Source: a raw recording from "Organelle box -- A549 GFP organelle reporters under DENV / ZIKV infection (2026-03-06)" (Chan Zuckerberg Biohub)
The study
Live A549 human lung adenocarcinoma cells, each well carrying one GFP-tagged organelle marker, were imaged in 3D every 6 h on a spinning-disk confocal under four conditions: two uninfected replicate wells, Dengue virus and Zika virus.

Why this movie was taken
It is one field of an uninfected control, well B4, among 34 fields listed for this marker (17 uninfected, 9 Dengue, 8 Zika), collected so that infected and uninfected wells can be compared. Left: GFP-tagged ATG101, a marker for autophagosome formation sites, as a maximum projection that may not span the cells' whole depth; it is reduced in size, shown at gamma 0.7 with fixed contrast, and the brightest parts can saturate. Right: label-free phase of the same field, one plane, reconstructed from brightfield. Scale 0.353 µm per pixel. There are only 4 frames, at 0, 6, 12 and 18 h after the first, so cells can move, divide or detach unseen between them. No virus was added to this well. No correction for bleaching, drift or focus was added. Fields of one well may overlap and are not independent replicates. Nobody chose the field for what it shows.

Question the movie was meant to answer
In uninfected cells, how are the ATG101 signal and the cells' number, shape and arrangement at each time point, and do they change over 18 h?

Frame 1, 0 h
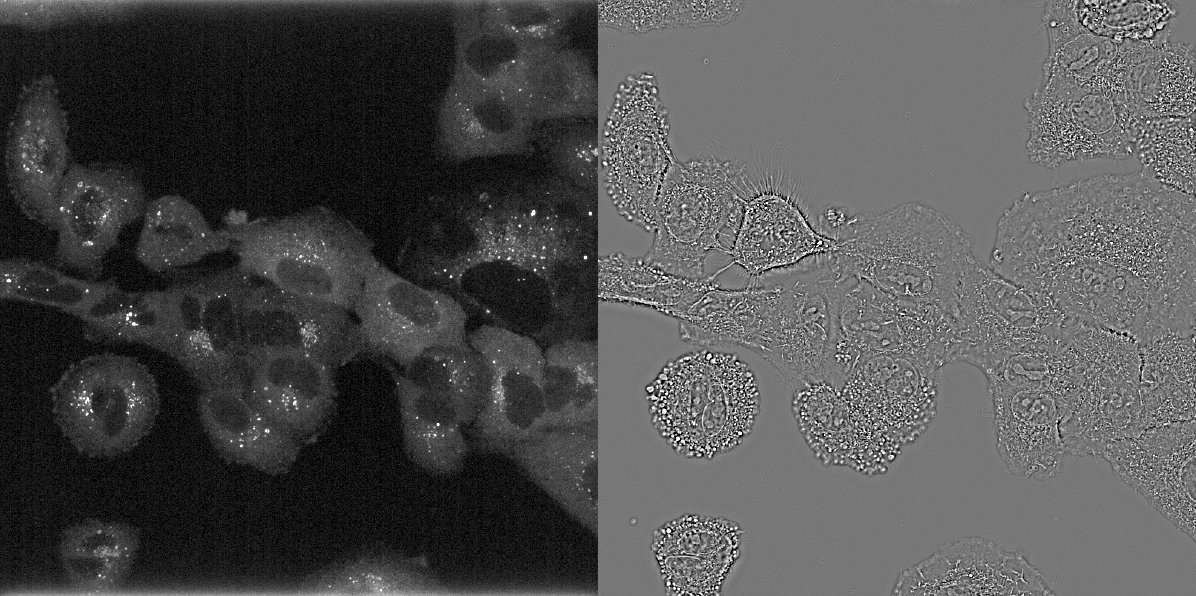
These A549 lung epithelial cells carry GFP-tagged ATG101, a subunit of the ULK1 complex (with ULK1, ATG13 and FIP200) that starts autophagosome formation. From other work, ATG101 binds and stabilises ATG13, and the complex is assembled whether or not cells are fed (PMC3330011, PMC5900756). In well-fed cells mTORC1 restrains it and most stays cytosolic; when autophagy starts, it gathers transiently at sites near the ER. Without virus, this well asks how much ATG101 clusters at rest, and whether 18 h of culture alters that or the cells' growth and arrangement.

At the start, most ATG101 is diffuse in the cytoplasm and largely excluded from nuclei, with bright puncta in most cells, as expected if most of the pool is not recruited to initiation sites and basal autophagy is running. Many puncta crowd beside nuclei, tightly in some cells of the central group. Some are probably initiation sites, but autofluorescent lysosomes could also contribute, and one time point cannot measure flux.

About 25 cells, counting those cut by the edges, cover a little under 60% of the substrate: a connected band of flat cells, further groups toward the edges, and two isolated rounder bodies with granular margins. Each of these two already holds a pair of nuclei pressed against a fine line, so each is either binucleate or two daughters still in contact. One compact cell at the band's edge bears fine radiating fibres, probably retraction fibres left as it pulled in. The open substrate leaves room for spreading, migration and division.

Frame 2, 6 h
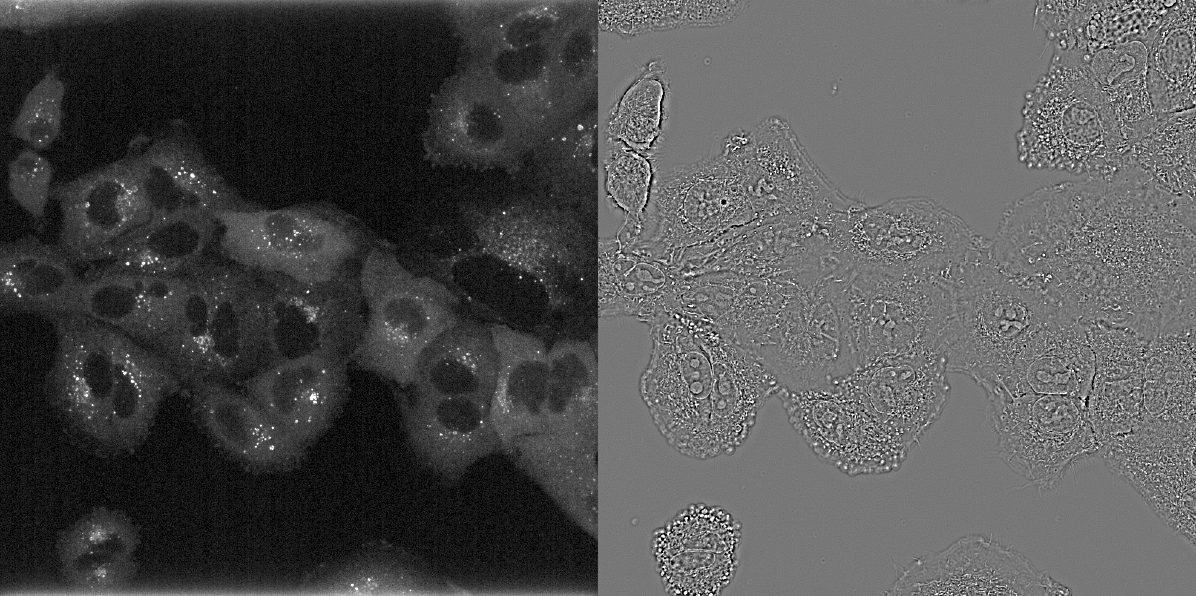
The culture is still growing and knitting together, as expected of uninfected A549 cells with room to spread. Where one elongated cell sat beside the band, two small, narrow cells now lie end to end, probably daughters of a division in the unseen 6 h. The compact cell with retraction fibres is no longer recognisable, and two flat cells occupy its area; it may also have divided, or spread while a neighbour moved in. The rounded cell below the band, still with two nuclei, has spread and now meets it.

ATG101 keeps its resting pattern: diffuse cytoplasm, dark nuclei and puncta beside nuclei, with no obvious field-wide rise. Two central cells retain tight clusters at similar positions. In other work, individual initiation sites last only minutes, so these clusters reflect either repeated assembly in one region or longer-lived structures such as lysosomes. The large flat cell shows fewer bright puncta, though a projection missing some depth could contribute.

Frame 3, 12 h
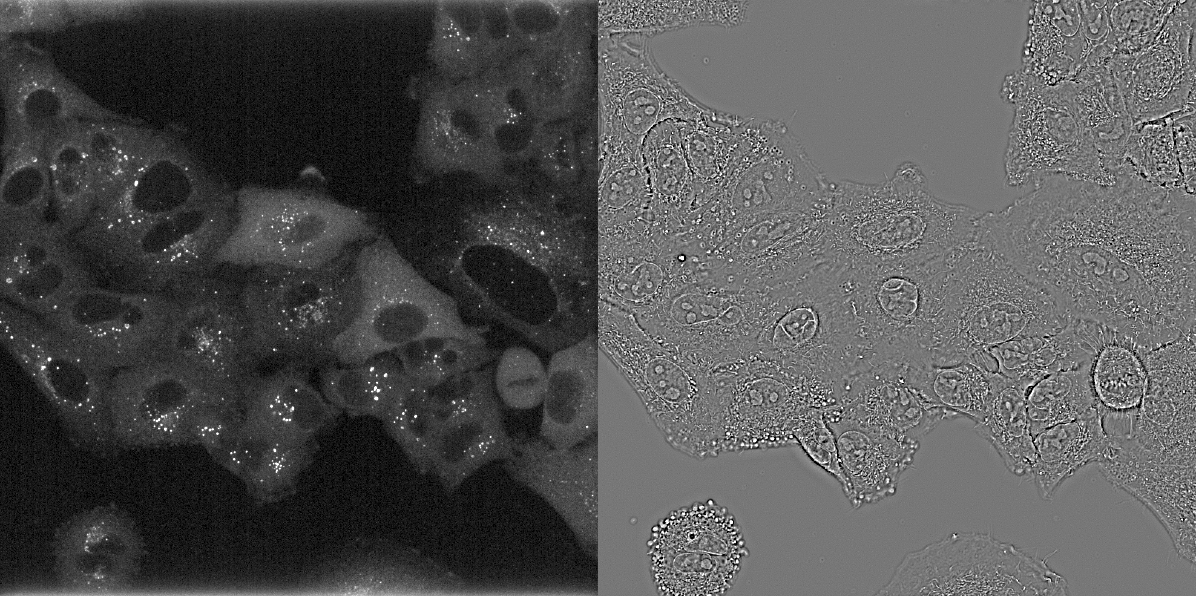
Growth continues, and one cell is now caught in mitosis. Beside the large flat cell, a cell has rounded up on radiating retraction fibres. Its ATG101 is smooth, with almost no puncta, and a bar across its middle is probably the metaphase plate excluding cytosolic GFP. One study of ATG13 puncta finds autophagy initiation repressed in mitosis (PMC7138195), while another reports that CDK1 acting on ULK1 and ATG13 promotes mitotic autophagy (PMC7282624). This cell cannot decide, since its flat interphase neighbour also has few puncta.

The band has gained cells. Flat cells fill the area of the narrow pair, which probably spread and joined, and several small cells crowd where broader ones lay near the lower right edge. Two single-nucleus cells now occupy the place of the "binucleate" cell below the band, so it was probably two closely pressed cells. The granular cell stays isolated, with a separate ATG101 cluster beside each of its two nuclei.

In two flat central cells, the nuclear profiles have become compact (about 14 µm across), sharply outlined and creased, and puncta now overlap them. These nuclei have probably rounded up or folded, so cytoplasm lies above or below them; early mitotic entry is another possibility.

ATG101 elsewhere remains diffuse with perinuclear puncta and no clear field-wide shift. The central clusters persist but look looser. Individual puncta are too small here to show whether they are vesicles with a lumen.

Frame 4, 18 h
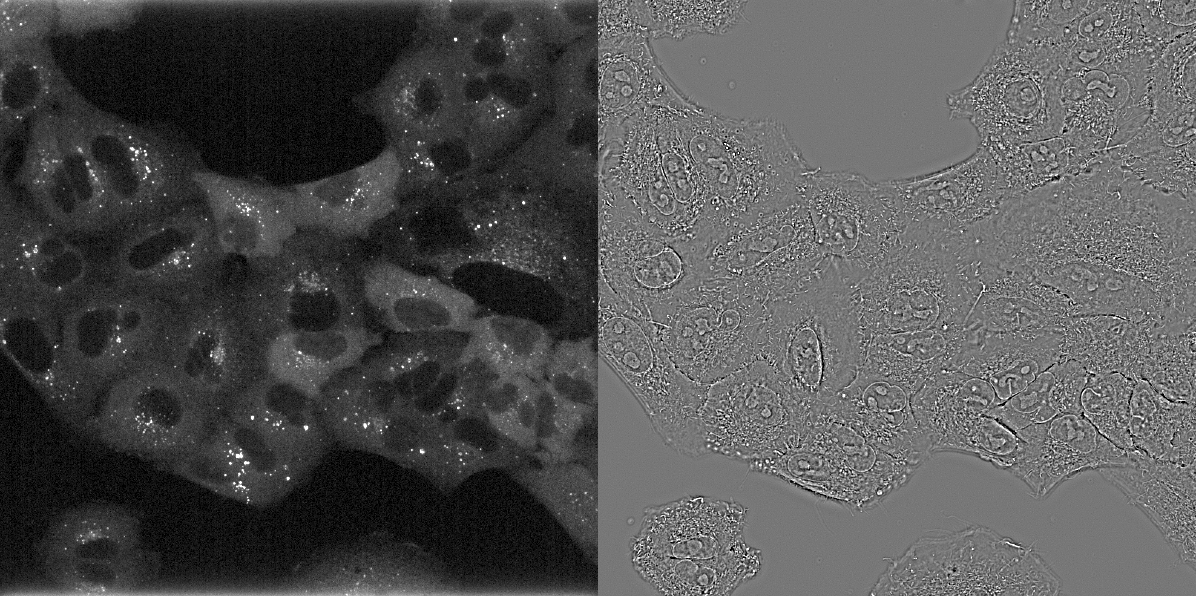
The cells keep dividing and closing their open substrate, of which they now cover about three quarters. The mitotic cell has finished division: no rounded cell remains beside the large flat cell, and flattened cells with similarly strong diffuse ATG101 occupy its area, probably including its daughters. Each of two other strongly expressing cells seems to have been replaced by a matching pair. They probably divided unseen, each daughter inheriting a similar share of the GFP-tagged protein, though migration could also bring similar cells together.

One of the upper pair now bridges the band to the neighbouring group along a smooth concave edge, suggesting a tensed margin. The granular cell has spread and lost much of its blebbed outline, but stays isolated. Of the two central cells with compact nuclei, one appears to have a broad, faintly outlined nucleus again, while the other nucleus stays narrow and sharply outlined.

Puncta lie beside nuclei in both matched pairs, so the perinuclear arrangement is probably rebuilt after mitosis. They are sparser in the small flattened cells where the mitotic cell stood, as its flat neighbour already was at 12 h. Across the field, ATG101 still combines a diffuse pool with uneven puncta. Over 18 h, growth and crowding changed this control more clearly than ATG101 distribution did, although autophagic flux remains unmeasured.

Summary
ATG101 belongs to the ULK1 complex, which starts autophagosome formation; in fed cells most of it is known to stay cytosolic. Here the uninfected A549 cells kept a diffuse cytoplasmic pool, dark nuclei and puncta beside nuclei while the culture filled in.

At 0 h about 25 cells formed a loose band with separate groups and isolated cells. By 6 h cells had spread and joined the band, and a narrow pair suggested an unseen division. At 12 h the band was broader and more crowded, one cell was rounded in probable metaphase with smooth ATG101, and two flat central cells had compact, creased nuclear profiles. By 18 h flattened cells occupied the mitotic cell's place, and two other strongly expressing cells appeared to have become matched pairs. One of these cells helped bridge the band to the neighbouring group along a smooth concave edge. Puncta lay beside nuclei in both pairs, so the interphase arrangement is probably restored after division. No rounded, dying cells were evident.

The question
The movie answers this partly. Cell arrangement is clear: a loose band at 0 h becomes a broad, nearly continuous sheet at 18 h, with open substrate remaining above and below. Covered area rises from about 57% to 61%, 69% and 74%. Nuclei rise from about 29 to about 44 by eye, including those at the edges, with entry from outside the field possible. Many cells flatten. Granular margins come and go: one cell of the upper group gains them at 6 h and has largely lost them by 12 h, and the isolated cell loses most of its own by 18 h without joining.

ATG101 shows diffuse signal plus uneven puncta at all four times. Mean signal per covered area stays within about 10%, and bright puncta stay at 17 to 18 per 1000 µm². Two other uninfected fields, one from this well and one from the other, are similarly steady. Subtle change cannot be excluded: the projection may miss depth, bright puncta saturate, and bleaching was uncorrected. Flux and short-lived assembly events are beyond 6 h sampling, and one field cannot represent the well.

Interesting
1. Puncta stay near nuclei, and central clusters recur at 0, 6 and 12 h, probably also at 18 h. Since ATG13 puncta are reported to last about 3 min (PMC7138195), some may be lysosomes or other long-lived vesicles, or sites repeatedly renewed. Confidence is moderate for recurrence, low for identity. Imaging every few seconds with FIP200, LC3 and LAMP1, plus untagged cells for autofluorescence, would test this.

2. The very large flat cell keeps a huge dark nucleus, about 35 to 40 µm long against roughly 15 to 23 µm in measured neighbours, and no division of it is evident in the four frames, while neighbours appear to divide. It could be polyploid or senescent. Confidence is high for size, low for cause. DNA content, EdU incorporation and senescence markers would distinguish these.

3. The isolated granular cell holds two nuclei facing each other across a line from 0 h on, and at 6 and 12 h each has its own ATG101 cluster. It could be binucleate after failed cytokinesis, or two closely pressed daughters, as an earlier "binucleate" cell probably was. Confidence is low. A membrane dye with DNA stain in 3D, and frequent imaging, would decide.

